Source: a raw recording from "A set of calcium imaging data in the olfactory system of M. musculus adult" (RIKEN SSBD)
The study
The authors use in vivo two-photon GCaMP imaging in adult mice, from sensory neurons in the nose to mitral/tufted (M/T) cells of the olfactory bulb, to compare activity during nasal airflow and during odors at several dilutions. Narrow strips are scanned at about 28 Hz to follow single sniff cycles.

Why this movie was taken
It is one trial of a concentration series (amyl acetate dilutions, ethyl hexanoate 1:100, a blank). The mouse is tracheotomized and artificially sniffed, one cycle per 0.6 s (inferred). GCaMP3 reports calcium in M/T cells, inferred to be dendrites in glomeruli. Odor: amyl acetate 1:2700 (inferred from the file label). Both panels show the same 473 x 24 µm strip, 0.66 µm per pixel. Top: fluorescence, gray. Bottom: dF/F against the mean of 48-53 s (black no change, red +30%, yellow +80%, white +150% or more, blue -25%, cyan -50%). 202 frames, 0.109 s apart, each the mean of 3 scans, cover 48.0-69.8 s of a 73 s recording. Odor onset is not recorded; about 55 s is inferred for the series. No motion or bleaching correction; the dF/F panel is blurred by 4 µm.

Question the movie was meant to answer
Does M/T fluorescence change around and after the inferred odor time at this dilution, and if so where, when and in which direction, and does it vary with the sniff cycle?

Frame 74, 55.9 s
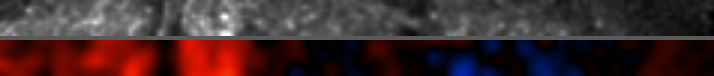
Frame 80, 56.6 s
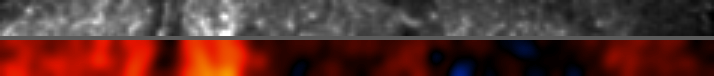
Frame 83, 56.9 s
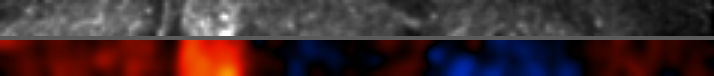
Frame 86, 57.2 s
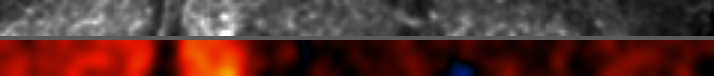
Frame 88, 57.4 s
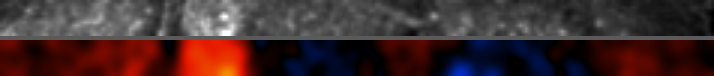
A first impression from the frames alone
A bright cluster dims for about 6.5 s and then reappears, possibly marking the odor window by inhibition. In the gray strip the cluster is plain before 55 s, faint from about 55.4 to 61.4 s, and visible again from 61.7-62.3 s. Its dF/F spot is the deepest and most persistent decrease in the strip (locally about 25% low at 55.5 s). It stays low at sampled sniff crests as well as troughs, then nearly clears by 62.3 s. The notes averaged this spot with surrounding dendrites that stay low until 65 s, which hid the return. The roughly 55-61.5 s window fits the inferred odor period better than the block's long decay does. Odor-evoked suppression of tonic activity in one process or cell, by local inhibitory interneurons, is an inference. It starts before the block's strong rise, so the block is unlikely to be its source. A reversible focus shift when airflow switches is the main alternative, because nearby puncta also lose contrast.

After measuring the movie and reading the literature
One nerve-cell structure dims in every odor trial
In one mouse's olfactory bulb, one bright nerve-cell structure dims by about 20% for five to seven seconds and flickers less with each sniff in 4 of 4 odor trials, but not in the single no-odor trial.

What cannot be tested here comes first: there is one mouse, one trial per condition, no z-stack, inert marker, drug or stimulus record. The dimming is measured; its cause is not.

The elongated cluster past the second dark gap does dim and return. With amyl acetate 1:2700 it falls 20%, from about 55.0 to 61.8 s, and recovers most of its contrast. The same structure falls 18.7, 20.8 and 18.9% in the other 3 of 3 odor trials, against 5.4% in the only blank. The lowest 5.8 s window starts between 55.0 and 55.4 s in 4 of 4 odor trials; the blank's lowest is only -6.6%, at 59.1 s. In 4 of 4 odor trials this is the deepest decrease in the strip.

The flicker with each sniff also shrinks. After dividing by current brightness, it falls by 24-34% in 4 of 4 odor trials and returns; in Aa 1:100 this is weak (z 2.0), and in the blank absent (z 0.4). Dimming alone would leave that ratio unchanged. A distant, probably focus-sensitive punctum is stable, there is no lateral shift, and the ring around the cluster loses rather than gains light. Averaging three scans cannot make a six-second drop.

Several results go the other way. The cluster already drifts down before onset in 3 of 4 odor trials. Neighboring structures lose 15-19% of their fine contrast in the three amyl acetate trials, against 8% in the blank, so a local focus change is not excluded. In Aa 1:100 the flicker recovers by 58.4-61.2 s while the cluster is still dim, and some other regions lose modulation too. A sniff crest near 55.4 s is weak or missing over much of the strip in odor trials, so a brief valve effect is possible.

I still favor suppression of ongoing, airflow-paced activity (about 80%). The first reader's local inhibitory interneurons are plausible but untested: reduced sensory input would look the same. Whether suppression comes before excitation is not settled.

The nearest paper opened, PMC11908152, reports suppressed-only M/T glomeruli in concentration series, 14% of 915, with suppression scaling with excitation. PMC8578712 reports suppressed M/T tufts. What is left here is one structure whose depth does not visibly scale over 27-fold dilution while its sniff rhythm weakens. That is a new case of a known kind. The probable source paper could not be opened. Repeat trials with a structural marker, sensory-axon imaging and synaptic block would decide.

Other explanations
1. Reduced sensory drive to this glomerulus (OSN inhibition, or masking of its airflow response), about 25%. Predicts the same trace; untested, needs sensory-axon imaging.
2. Airflow change at the odor valve, about 10% for the whole window. For: a crest near 55.4 s is weak or missing over much of the strip in the odor trials, present in the blank (a check plot); the mid region in Aa 1:2700 and 1:900 and the neighboring neuropil also lose modulation. Against: left and right regions keep theirs in Aa 1:2700 and 1:900, and in Aa 1:100 the mid region rises at 55.3-55.4 s. Left modulation does fall late in Aa 1:100 (0.044). Whether the blank switched the valve is unknown.
3. Local focus change, about 10%. For: neighbors' fine contrast falls 15-19% in 3 Aa trials (blank 8%), and the stable punctum is about 90 um away. Against: that punctum, normalized sniff modulation, the dimmed ring, the return. Needs a z-stack.
4. Spontaneous drift, about 4%: the blank dips briefly near 59.5-60 s (to about -16% in one block) and its map resembles the odor maps (r 0.55-0.78), but its lowest 5.8 s window is only -6.6%.
5. Bleaching, display, averaging or excerpting, about 1%. Measured in gray frames, not dF/F. Averaging 3 scans samples each 0.6 s sniff about 5.5 times and cannot create a 6 s drop; smoothing and the edge-cut ROI can change its size; one optical plane cannot reveal axial shift.

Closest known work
NEAREST: PMC11908152 (passages and results opened): two-photon M/T glomeruli over five concentrations, including isoamyl acetate; 14% of 915 categorized are suppressed-only, and suppression scales with excitation in the field. Same: sustained suppression at one site across concentrations beside excited glomeruli. Differs: awake mice; here 1 structure, artificial sniffing, a depth that does not visibly scale, and loss of sniff modulation. Left as new: only that combination, in one structure.
PMC8578712 (passages opened): odor decreases GCaMP6f in M/T tufts, read as inhibition of ongoing spiking; persists after GABA-B block, removed by APV+NBQX. Differs: pharmacology, glomerular ROIs.
PMC6597857 (passages opened): cites odor suppression in about a third of MTCs; detection depends on baseline activity. Differs: 0.25 Hz inhalation.
PMC13116878 (passages opened): airflow drives basal glomerular activity.
PMC3610170 (passages opened): no matching case in those passages.
PMC6367436, PMC4801895, PMC7335155: abstract openings only.
Economo 2016 and Inagaki 2020: seen only as citations.

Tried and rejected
Lateral motion, repeated frames and saturation as causes. Uniform dimming as the source of reduced sniff modulation: modulation divided by brightness still falls. Strip-wide loss of airflow for the whole window: not supported, though one weak crest at onset is unexplained. The punctum at x 433 as a partner: rejected, it fades in the blank too. Not excluded: a local axial focus change. Failed: automatic cluster onset in Aa 1:100. Dropped from my first draft: that modulation is simply halved, and that the fall reliably precedes excitation.

